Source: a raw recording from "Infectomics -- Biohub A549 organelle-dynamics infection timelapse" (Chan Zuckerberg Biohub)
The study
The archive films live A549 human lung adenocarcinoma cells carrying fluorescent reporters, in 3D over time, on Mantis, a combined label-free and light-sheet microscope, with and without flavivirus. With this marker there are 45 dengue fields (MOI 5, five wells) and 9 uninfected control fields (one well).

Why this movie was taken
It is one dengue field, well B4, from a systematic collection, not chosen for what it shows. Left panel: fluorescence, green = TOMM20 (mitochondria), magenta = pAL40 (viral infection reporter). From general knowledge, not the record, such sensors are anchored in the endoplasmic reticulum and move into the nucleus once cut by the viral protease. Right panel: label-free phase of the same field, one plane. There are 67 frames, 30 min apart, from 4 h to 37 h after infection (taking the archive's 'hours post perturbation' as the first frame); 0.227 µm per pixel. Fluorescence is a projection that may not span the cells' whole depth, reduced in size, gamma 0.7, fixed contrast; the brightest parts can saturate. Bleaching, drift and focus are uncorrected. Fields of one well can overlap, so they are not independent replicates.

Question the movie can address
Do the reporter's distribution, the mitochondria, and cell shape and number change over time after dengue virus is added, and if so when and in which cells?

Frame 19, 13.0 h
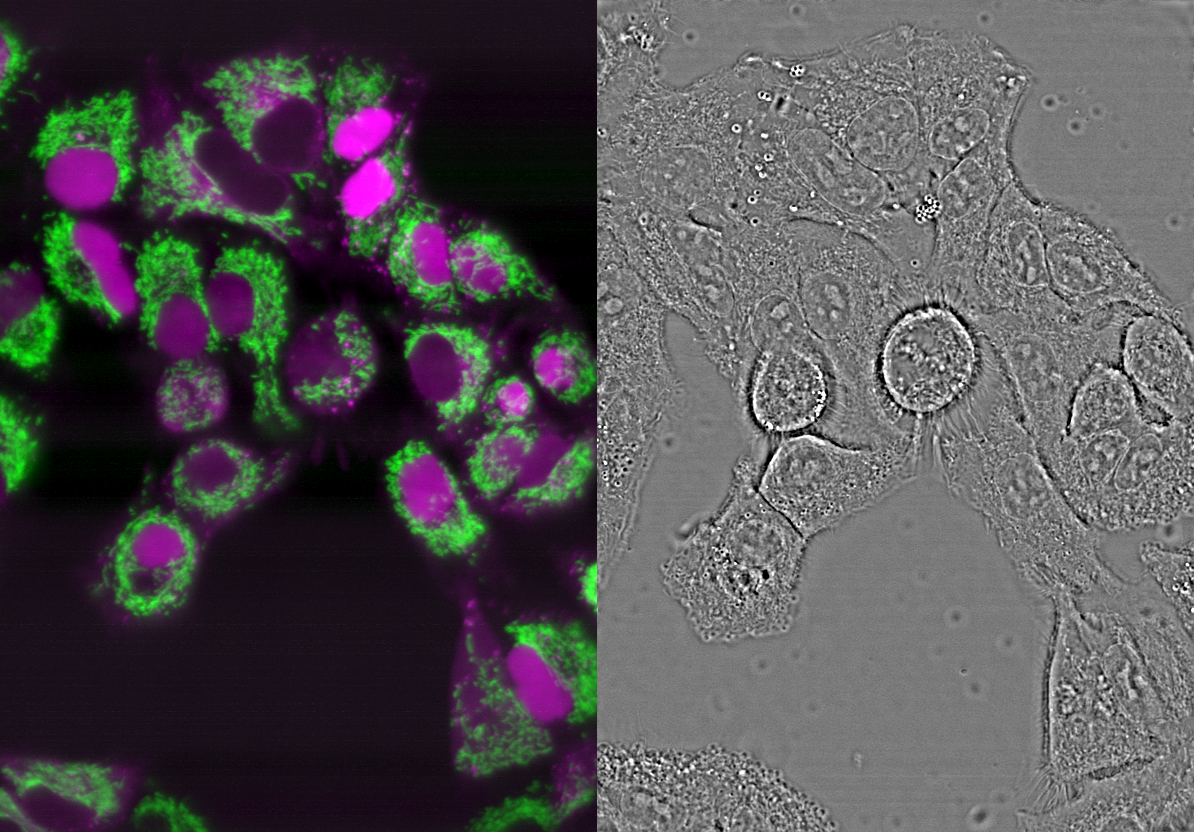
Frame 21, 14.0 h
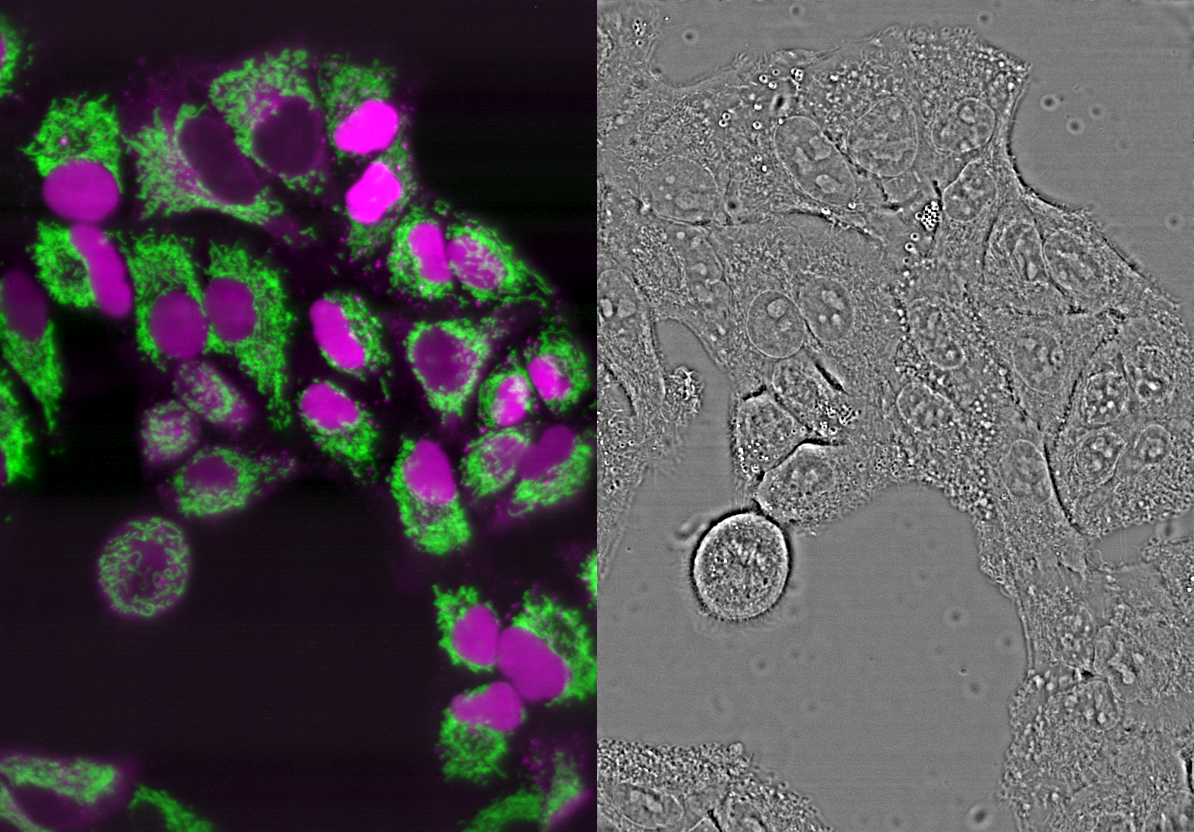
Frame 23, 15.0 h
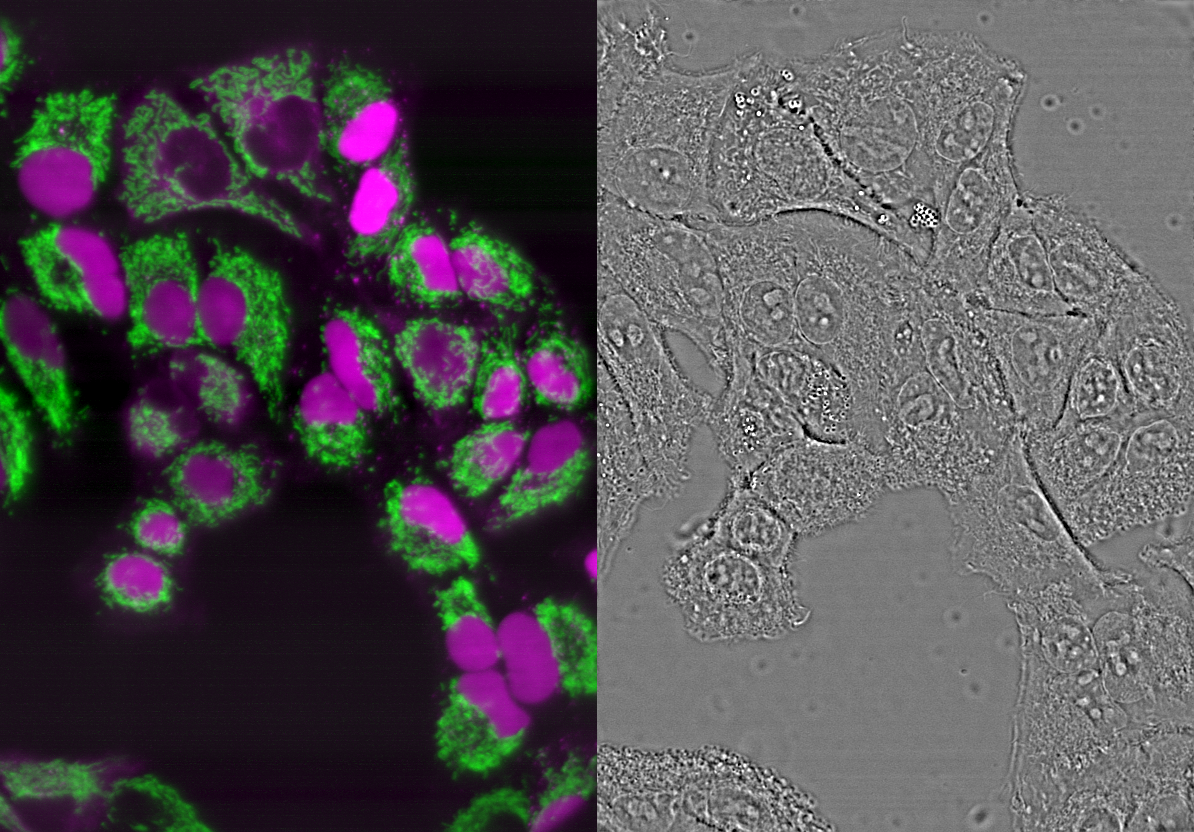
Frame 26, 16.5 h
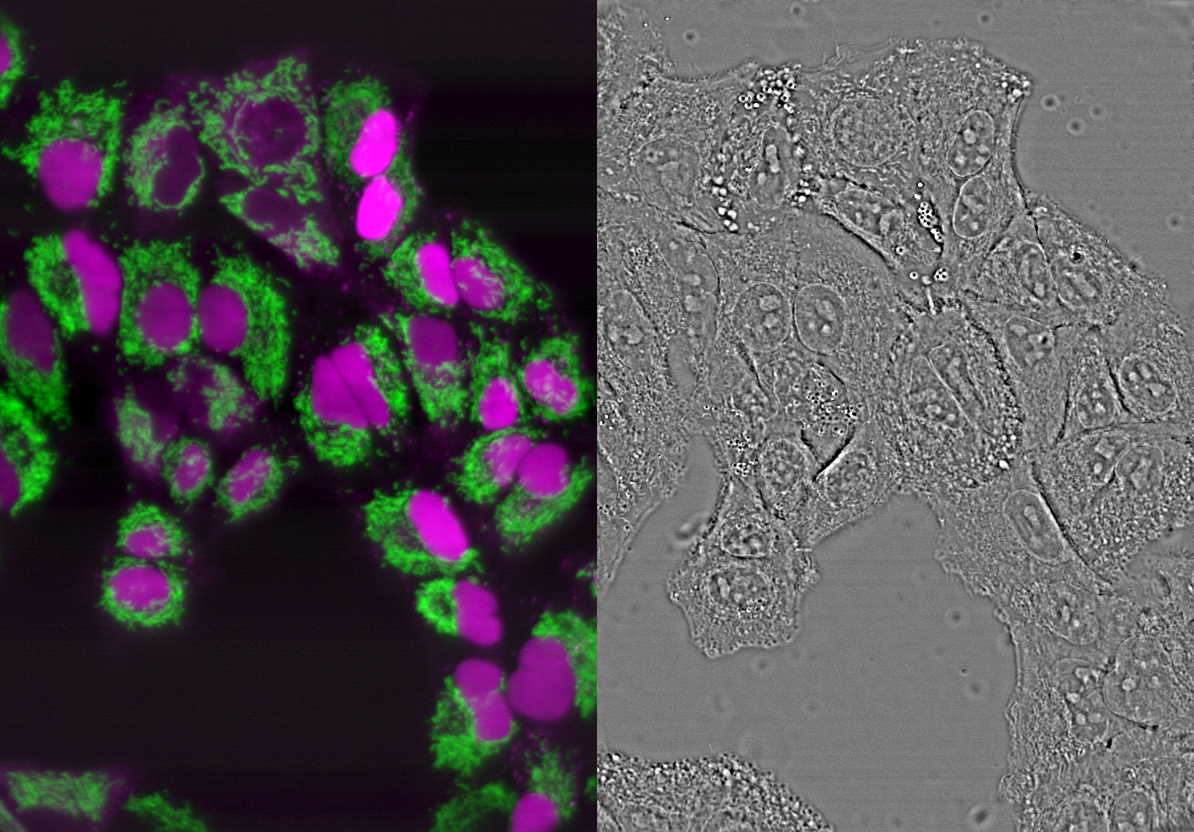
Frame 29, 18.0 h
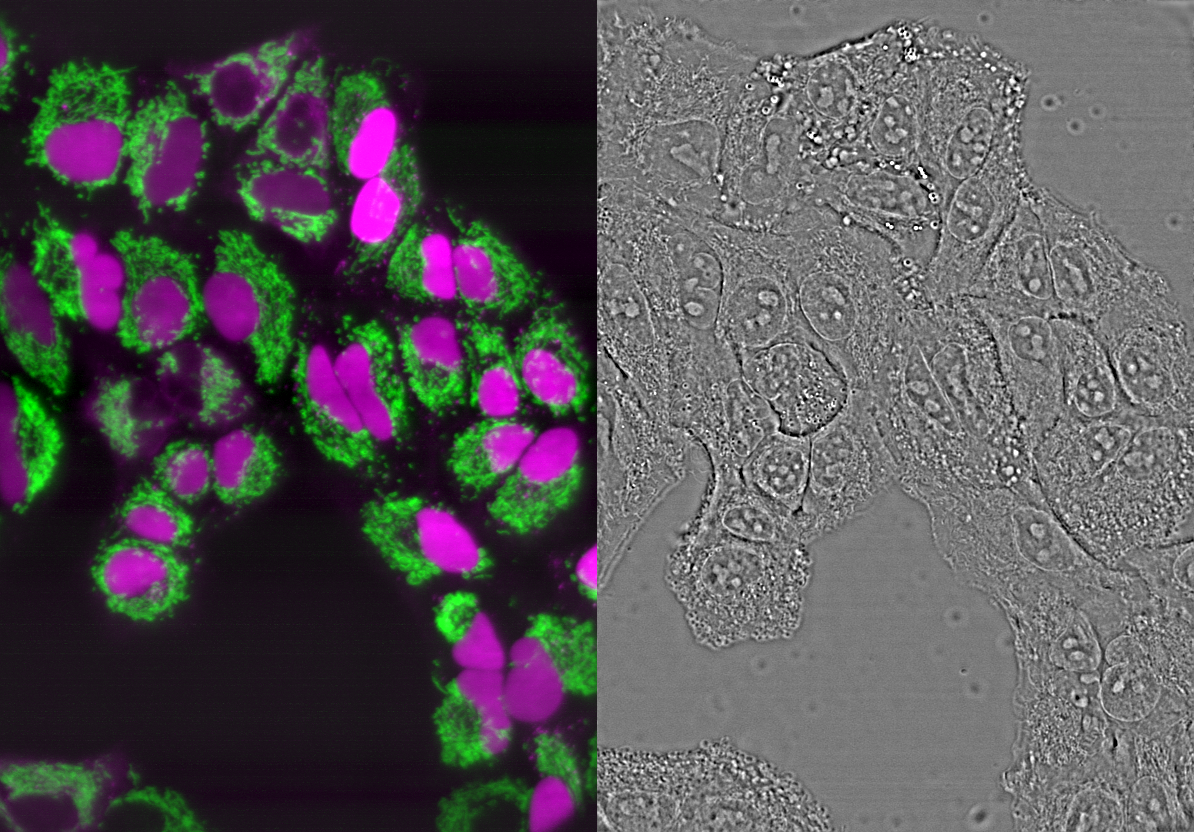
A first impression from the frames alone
A persistent mitochondria-free pocket sits in the bend of a reporter-positive nucleus. Seen: from about 12-13 h to 20.5 h, mitochondria ring a rounded TOMM20-poor zone that lies against one side of this nucleus, and the nucleus is elongated and bent around it. The zone persists for hours while the cell stays spread, so it is not mitotic rounding. Established: flaviviruses build membrane-rich replication areas from perinuclear ER. Inference: the pocket may be such an area, or an enlarged Golgi/centrosome region, pushing mitochondria outward and indenting the nucleus. It would precede the vacuoles by many hours and could be a label-free sign of infection.

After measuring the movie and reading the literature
Mitochondria-poor pocket beside a dengue-reporter-positive nucleus
One dengue-exposed lung cell kept a mitochondria-poor pocket in the bend of its reporter-filled nucleus for about ten hours; similar pockets were scored 8 times in three dengue fields and never in three uninfected fields, and they resemble a compact viral compartment already described, though nothing here stains what is inside.

What cannot be tested comes first: nothing here labels ER, viral RNA or protein, Golgi or centrosome, so the pocket's contents are inferred, and control nuclei carry no label, so nuclear bending was not compared.

The observation holds for the one cell traced. A daughter born at frames 11-12 keeps a mitochondria-poor zone on the concave side of its bent, reporter-filled nucleus from frame 13 (10 h) to frame 34, fading by about frames 52-58. TOMM20 falls to 0.30-0.57 of the surrounding ring in 16 of 21 frames; in four it is 0.73-0.83 and in one the profile finds no dip. Usable outlines give about 14-43 um2. Strands cross the zone, so "mitochondria-poor" is the right term. Phase shows cytoplasm, not a vacuole. The reporter-positive mother had no pocket. The projection may miss depth, so size and darkness are approximate, but controls share it.

A raw count of holes in the mitochondrial signal did not separate infected from control fields. Shuffled and scored without the reporter, pockets were 8 of 26 holes in dengue and 0 of 35 in controls: 5, 3 and 0 by dengue field, 0, 0 and 0 by control field, over similar mitochondrial area. I then checked the reporter filter, which could have hidden control pockets: 9 control holes had been removed, of which 1-2 are weak candidates. Holes are not independent cells, blinding was imperfect, and all controls are one well, so no p value is claimed; the excess is a lead, not a frequency.

The best explanation, about 0.5, is a compact ER replication compartment around the centrosome and Golgi. This is described: Zika, and similarly dengue-2, builds a juxtanuclear viroplasm that bends the nucleus into a bean (PMC8699624). Related perinuclear compartments are in PMC10754076 and, for WNV and Zika in A549, PMC13288479, where mitochondria in WNV-infected cells condense onto the cluster, which fits a mitochondria-poor pocket only in part. A Golgi/centrosome zone, perhaps enlarged, is a serious rival at 0.3.

That the pocket pushes in the nucleus is not shown. The nucleus was bent when first judged after division and has clefts on its convex side, so post-mitotic lobing may explain the bend.

What remains as new is narrow: a live, mitochondria-poor zone visible at 10 h after a division and later lost, in one cell, against 48 h for mature dengue viroplasms in another line. Staining for dsRNA, NS3, ER, Golgi and gamma-tubulin at 10-20 h, and scoring more control wells with a nuclear label, would decide it.

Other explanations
(1) Ordinary or infection-enlarged Golgi/centrosome zone, about 0.3. For: position, appearance after division, later loss; one or two small reporter-filled juxtanuclear holes exist in controls. Against: 0 of 35 control holes scored, but open pockets in controls could be missed. It overlaps with the viroplasm, which forms around the centrosome with Golgi. Needed test: Golgi and gamma-tubulin stain, not possible here. (2) Post-mitotic shape, with a bent nucleus and a passive pocket, about 0.15 for the pocket and more likely for the bend. For: bent about 1 h after division; convex-side clefts. Against: in the galleries pockets also lie beside smooth rounded nuclei (seen, not counted). Needed test: pockets in undivided cells, traced; not done. (3) Early stage of the late vacuoles, under 0.05: no vacuole wall in phase. (4) Imaging: the projection may not span the full depth, so mitochondria above or below the imaged range could be missing and part of the pocket could be a depth effect. The same projection is used in controls, and the zone persists while nearby mitochondria stay sharp. Pure artefact under 0.05; exact size and darkness are projection-dependent. No averaging over frames was used; spatial smoothing was.

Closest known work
Nearest: PMC8699624 (opened, passages). ZIKV builds a toroidal ER viroplasm beside the nucleus, around the centrosome, Golgi associated; 'the nucleus is typically distorted into a concave bean-like shape adjacent to the viroplasm'; DENV-2 forms similar ones, mature at 48 h. Same: juxtanuclear compartment in the nuclear bend. Different: viral and ER stains, SNB19 cells, no mitochondrial result found in the passages read, later for dengue. PMC13517270 (opened, passages): ZIKV NS3 alone makes a similar structure. PMC13288479 (opened, passages): WNV and ZIKV in A549 cluster vesicles on one side of the nucleus at the MTOC in a vimentin cage; in WNV-infected cells mitochondria condense and colocalise with the cluster by 30 h, which may be the ring here or may contradict exclusion. PMC10754076 (opened, much of the Results read): perinuclear main replication compartments of 50-300 um2, smaller clusters below 50 um2, rising from 16 h for ZIKV, also in DENV. The pockets here (about 14-43 um2) are below their main size class. PMC12968617, PMC10766649: found by search, not opened. Left as new: only a live view of a mitochondria-poor zone, with its early timing and loss, in one traced cell.

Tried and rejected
The first automatic track followed the upper sister cell, discarded. Two other candidates were checked: the right-edge pair lacks a clear pocket, a lower-right cell shows one from about frame 23 to 31. Against the claim: a raw count of TOMM20 holes did not separate groups, 0.46, 0.21 and 0.32 per 1000 um2 mitochondrial area in dengue against 0.41 and 0.55 in control. By eye most control holes are nuclei, gaps and granule areas, so it was replaced by blind scoring. Against: 18 of 26 dengue holes were not scored as pockets, and B3 had none. Six borderline items: 3 control (two apparently one cell with a smooth round body like a micronucleus) and 3 dengue; counting all of them gives 11 of 26 against 3 of 35. Against: filter check, a check, finds 1-2 weak candidates among 9 removed control holes. Reporter level inside the pocket is contaminated by nuclear blur and not used. Not run: the fraction of cells with a pocket, solidity of control nuclei, edge profiles in control cells (no nuclear label). No link between dengue and nuclear bending was tested.

